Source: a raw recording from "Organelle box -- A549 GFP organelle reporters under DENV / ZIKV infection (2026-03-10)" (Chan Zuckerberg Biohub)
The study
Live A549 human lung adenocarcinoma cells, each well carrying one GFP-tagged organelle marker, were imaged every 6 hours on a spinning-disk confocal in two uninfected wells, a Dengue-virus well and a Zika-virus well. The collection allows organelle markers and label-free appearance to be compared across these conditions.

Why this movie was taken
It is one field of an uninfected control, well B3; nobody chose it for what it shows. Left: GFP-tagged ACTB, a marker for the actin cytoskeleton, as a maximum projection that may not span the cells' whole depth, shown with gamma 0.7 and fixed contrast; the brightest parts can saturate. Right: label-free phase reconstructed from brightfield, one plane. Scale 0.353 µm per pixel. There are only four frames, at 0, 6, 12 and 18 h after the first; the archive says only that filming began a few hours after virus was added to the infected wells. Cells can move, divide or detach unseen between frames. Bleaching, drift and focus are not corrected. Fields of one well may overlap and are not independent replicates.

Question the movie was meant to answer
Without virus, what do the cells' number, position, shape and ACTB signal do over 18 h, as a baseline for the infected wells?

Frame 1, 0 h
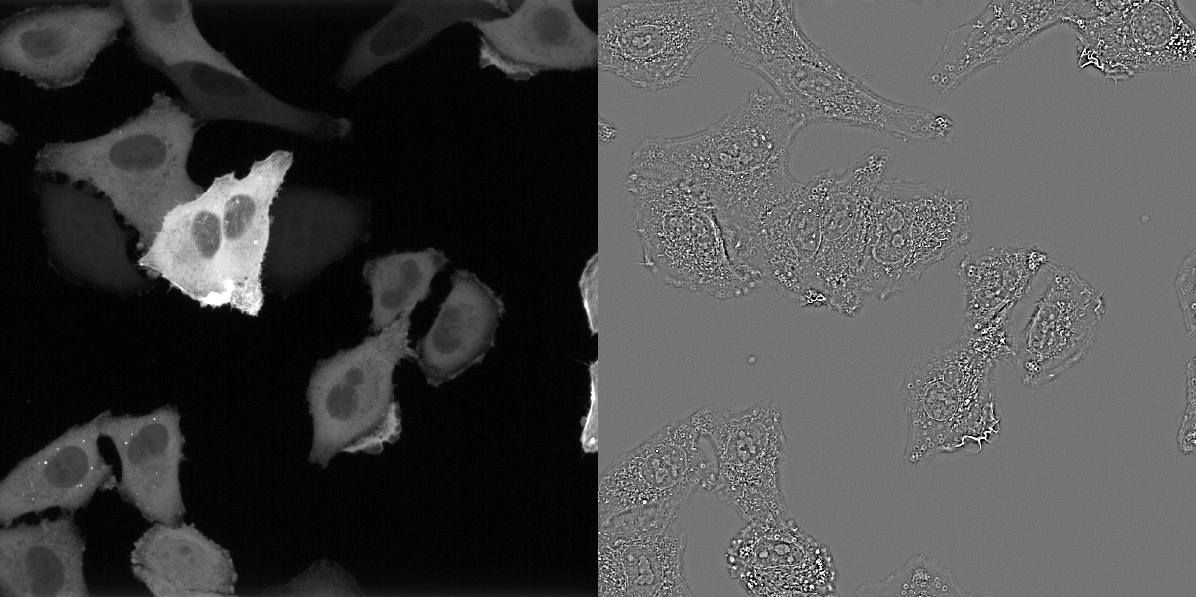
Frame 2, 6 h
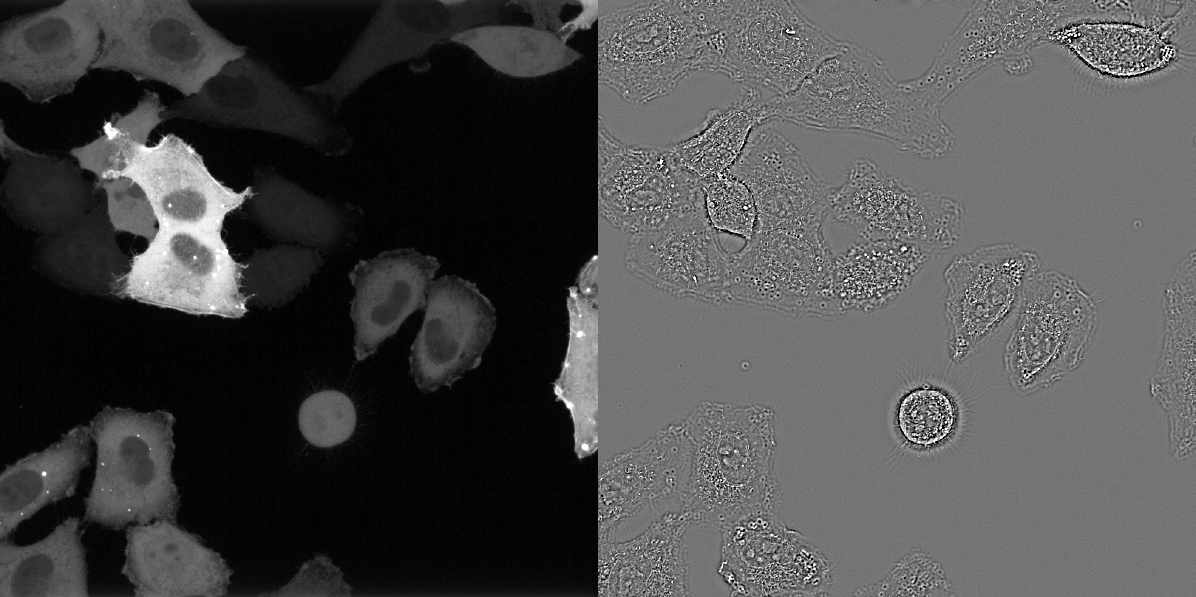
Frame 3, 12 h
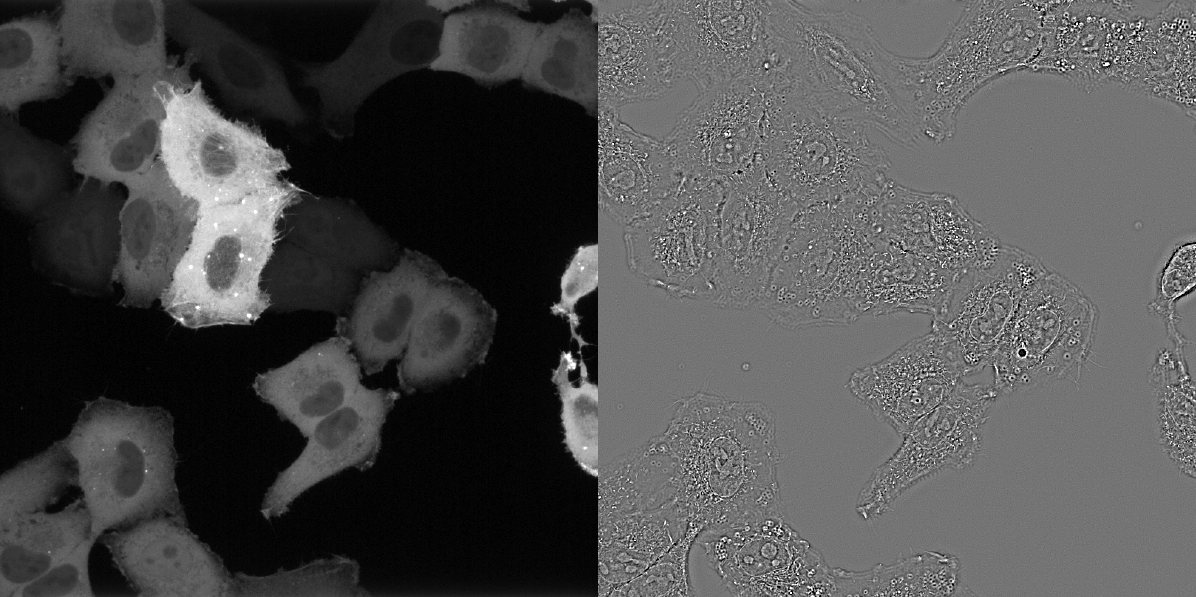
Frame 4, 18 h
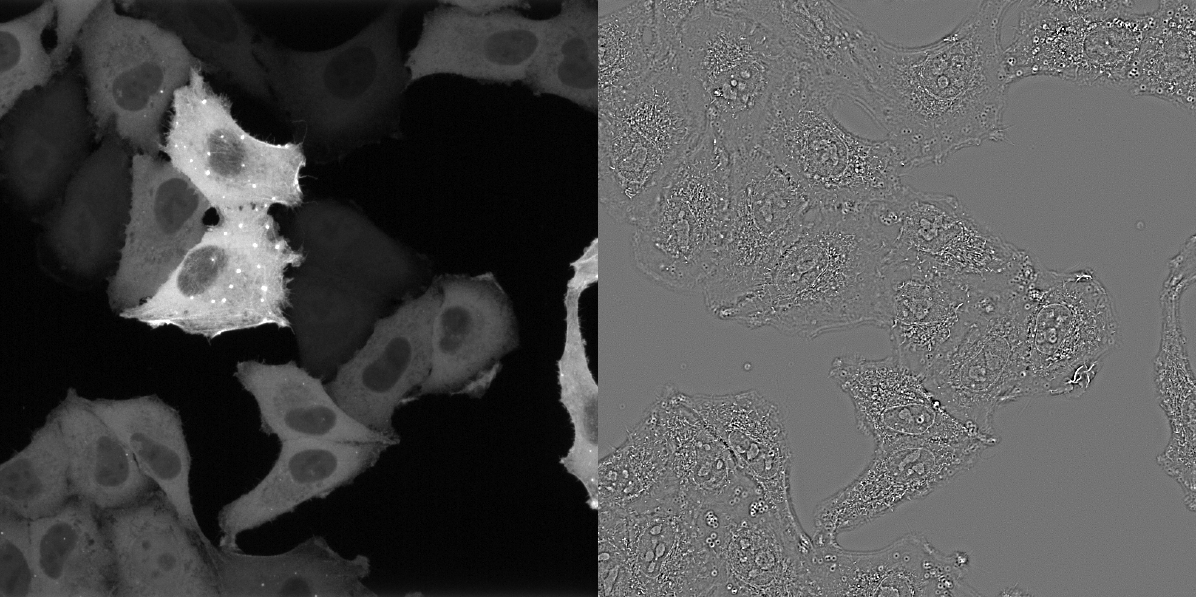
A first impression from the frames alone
ACTB-rich puncta accumulate steadily in the brightest pair. Seen: earlier counts were about 3, 12, 17 and 24 puncta at 0, 6, 12 and 18 h, faster than the roughly 1.6-fold growth in spread area, while the typical haze stayed within several percent. Rising expression alone therefore does not obviously explain them. Inference: they could be tagged-protein aggregates, actin on vesicles, podosome-like or adhesion clusters, or a response to repeated illumination. Actin puncta in an uninfected control matter, because the same spots in an infected well could be misread as viral.

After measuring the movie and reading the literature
Bright actin dots multiply in one cell pair
In an uninfected field of lung cancer cells with a glowing actin protein, small bright dots multiplied over 18 hours in one bright pair of cells but not in its neighbours, and similar dots occur with and without virus, so they are not in themselves a sign of infection.

First, what could not be tested. No dot can be followed across 6 h gaps, there is no second marker, and no well was spared the light. The cause of the dots is therefore inference.

What is seen is clear in one pair of cells. Round spots at least 25% above their surroundings number 4, 6, 15 and 26 at 0, 6, 12 and 18 h; the same detector on an inverted image finds 2 to 5. With a stricter 40% cut the counts are 3, 3, 7 and 17 against a null of 0 or 1. The pair spread 1.75-fold and its haze stayed level. Planted spots were recovered about equally in each frame, and edges did not sharpen. Focus and saturation thus do not explain the rise. The images are maximum projections of an unknown depth, so flattening cells could bring a few more dots into the slab; I cannot exclude that.

Does it generalise? Only partly. None of four other bright cells or pairs in other movies rose at every step, but three of the four ended above their start. In the same field as the main pair, two lower-left regions fell, 13 to 0 and 6 to 2; these are imperfect cases, one cut by the border and one containing two nuclei at the end. Whole-field density of strong dots ended higher in 5 of 6 fields, 4 of 6 once the null is subtracted, including all three other control fields; the main field is the exception. A looser threshold gives 3 of 6. A modest upward drift shared by the cultures, from light or ageing, is therefore a live rival, which I put at 25%.

I favour, at about 60%, small foci of tagged actin that form and vanish on schedules differing between cells, perhaps over such a drift. Dim cells carry them too, and the very bright Zika-well cell barely exceeds its null, so brightness alone does not set the number. Whether they are protein aggregates or actin on vesicles is open.

A cell-cycle link is only a lead: two rounded mitotic cells had none, but one Zika-well cell gained dots as one outline became two.

Nothing in the record describes this, and no paper on the dataset was found. The nearest result opened is round GFP-actin aggregates of mutant actin in worm muscle. What remains new is a count in one cell line. Its use is a caution: all four control fields, from two wells, show such dots, so in infected wells they are not by themselves evidence of virus.

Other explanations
1. A time effect shared by the culture (repeated light, medium, crowding): about 25% as main cause. For: 5 of 6 fields and 3 of 4 control fields after null subtraction end denser. Against: main field ends lower (1.80 to 1.33), its two lower-left regions fell, and the DENV cell fell. Cannot be tested without a well filmed only at 18 h.
2. Expression-driven aggregation as main cause: about 15%. For: bright areas of the main field hold more dots per area late (3.4 to 10.8 per 1000 um2). Against: haze in the pair did not rise; the very bright ZIKV cell had 0, 4, 1, 9 dots against a null of 4, 7, 2, 5; dim cells have dots.
3. Division clears dots and daughters regain them: about 10% as a contributor. For: 2 of 2 rounded mitotic cells had 0 dots; the DENV cell goes 19 to 5 when one outline becomes two; lower-left right box falls 6 to 2 when two nuclei appear. Against: the ZIKV cell goes 1 to 9 when one outline becomes two; a late-mitotic pair had 2 dots; rounded cells exceed the projected slab; no division was seen directly in these cells.
4. Podosome or adhesion clusters: about 5%; dots are scattered and partly over nuclei, but a projection cannot place them in height.
5. Focus, saturation or z-range artefact: below 10%. Focus and planted-spot tests are against; z-range cannot be tested.
6. Virus: not required, as 4 of 4 control fields have dots.

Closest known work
Nearest opened: PMC6446495. GFP-tagged mutant actin forms spherical cytoplasmic aggregates in worm muscle that phalloidin does not label; wild-type GFP-actin did not disturb structures. Same: round GFP-actin bodies in cytoplasm, counted per cell. Differs: mutant actin, worm muscle, no time course. What is left as new is only a descriptive count of dots in GFP-ACTB A549 cells over 18 h.
PMC4769141, opened: actin-GFP labels G- and F-actin with poor contrast and raises cell modulus. Differs: no puncta in the passages read.
PMC3380866, opened: WASH domains and branched actin on endosomes in 3T3 cells; a normal source of small actin-linked spots. Differs: marker is WASH, no 18 h counts.
PMC6675784, opened: stress-induced actin/cofilin rods and nuclear actin. Differs: rods, not round cytoplasmic dots.
PMC3098849, opened: no passage matched GFP-actin. PMC3236215, abstract only: actin comets in dynamin2-depleted cells.
No paper was found that counts GFP-actin dots per A549 cell over hours; the search covers open titles and abstracts only.

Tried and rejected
A loose detector (8-12% excess) picks filaments over nuclei and ruffles, and the inverted null matches it at 12%. Intensity-binned whole-field density mixes ruffles with dots: with its looser cut only 3 of 6 fields end denser, against 5 of 6 with the stricter cut, so the field trend depends on threshold. Gaussian fluxes rejected: clipped peaks and failed fits. The multinucleate-cell mask in other2 leaked into neighbours (871 to 8249 um2), so only its visible gain is noted. The other5 bottom cell (1, 7, 4, 18) rose overall but is cut by the field edge in frame 1, so it is left out of the count; it counts against my reading if anything. Mask overlays were checked: other3 touches the border and its frame 2 mask includes part of a neighbour; DENV centre and ZIKV masks go from one outline to two and identity there is inferred. Phase at dots versus cell: 16.7 vs 10.3, 10.0 vs 9.0, 7.4 vs 7.6, 9.6 vs 7.7, no consistent difference. A check failed and was rerun as a check. My first version said there was no common field trend; the null-checked recount did not support that and it was withdrawn.

